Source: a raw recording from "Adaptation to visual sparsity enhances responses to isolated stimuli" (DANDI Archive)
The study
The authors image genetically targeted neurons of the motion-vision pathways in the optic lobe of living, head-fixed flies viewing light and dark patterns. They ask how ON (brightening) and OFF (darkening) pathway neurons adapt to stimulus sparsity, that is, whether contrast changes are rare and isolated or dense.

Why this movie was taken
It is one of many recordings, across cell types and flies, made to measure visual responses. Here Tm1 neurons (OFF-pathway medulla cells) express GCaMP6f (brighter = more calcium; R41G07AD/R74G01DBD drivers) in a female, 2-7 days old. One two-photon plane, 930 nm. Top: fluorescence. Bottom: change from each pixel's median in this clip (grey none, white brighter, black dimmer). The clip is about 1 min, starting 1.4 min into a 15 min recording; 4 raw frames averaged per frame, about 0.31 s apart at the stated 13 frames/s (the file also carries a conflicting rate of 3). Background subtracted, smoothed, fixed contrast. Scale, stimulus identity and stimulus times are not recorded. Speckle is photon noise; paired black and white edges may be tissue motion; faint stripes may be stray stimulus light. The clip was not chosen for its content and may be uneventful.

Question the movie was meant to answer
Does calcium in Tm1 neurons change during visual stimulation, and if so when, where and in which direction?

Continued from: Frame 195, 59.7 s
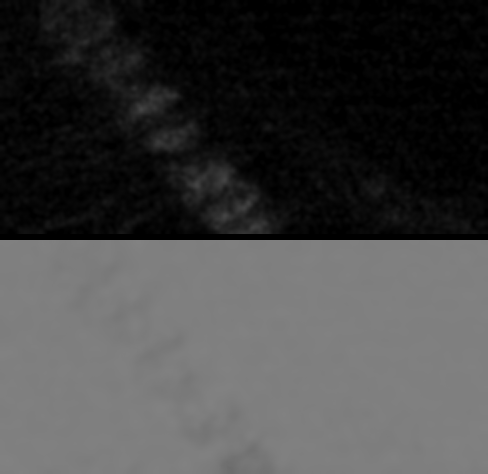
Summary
Tm1 neurons carry local OFF signals. From other work, L2 excites one Tm1 per column, and Tm1 terminals, confined to the first lobula layer, release acetylcholine onto T5 (PMC6338461). Here, probable Tm1 terminals, arrayed by column, fill with calcium within about 0.3–0.6 s and mostly relax within about a second, often together with axons leading to them.

At 0.0–0.6 s, activity passed from the outermost columns to the far cluster. After a separate outermost response at 8.9 s, it crossed the array in the opposite direction at 9.5–10.5 s, as a moving dark feature would cause. A possible second sweep at 10.8–11.1 s stalled in the compact terminal nearer the far cluster, which stayed high until 11.7 s. Later activity was mainly local: a short ordered run through three columns at 18.5–19.1 s beside outermost responses at 19.1–19.4 s, the outermost end and then most of the array at 31.1–31.7 s, the outermost end at 37.8, 39.4, 48.9 and 53.2 s, and single columns at 41.5, 44.9, 48.3 and 56.3 s. The array lay near rest at 8.0–8.6, 22.8–23.1 and 33.2–33.8 s and at 59.7 s.

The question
The movie answers this partly. Tm1 calcium clearly changes, almost always as brief rises above a low baseline. The rises occur in terminals and some axons, column by column. The clearest evidence is the broad activity at 0.0–0.6 s, the wave at 9.5–10.5 s, the uneven burst at 31.7 s and the quiet array at 59.7 s. Quiet levels lie about 20–30% below median mainly because the median includes activity. The far cluster's quiet level also drifts down by roughly a fifth over the minute, so dips there are not evidence of suppression. In other work Tm1 responded to OFF but not ON bars (PMC8371135). Because stimulus times and contrast are unrecorded, the movie cannot show that darkening caused any rise, or test adaptation to sparsity. The conflicting frame rates also make all durations provisional.

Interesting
1. Waves crossed the array in opposite directions early, taking most columns to about six to eight times their median, whereas later bouts were mostly local and reached two to three times, except at the outermost end. The stimulus may have changed from moving features to small scattered ones, the cells may have adapted, or chance darkenings may have looked ordered. I am confident of the recruitment order and the size difference but unsure of their cause. Aligning responses with stimulus frames and mapping each column's receptive field would test this.

2. The compact terminal nearer the far cluster climbed from 11.1 to 11.7 s while its neighbours decayed, and it later responded alone at 41.5 and 44.9 s. Repeated or sustained drive is likely, with moderate confidence; slower calcium clearance is less likely because its later decline was normal. Single and paired OFF flashes, with voltage imaging, would separate these.

3. Outermost terminals responded at 8.9–9.2 s and again strongly at 10.5 s, and likewise at 37.8 and 39.4 s, so any refractoriness was brief or incomplete. The re-firing is clear, but saturation and unknown contrast hide changes in gain. Paired darkenings of fixed contrast at varied intervals, measured on unsaturated raw data, would quantify recovery.

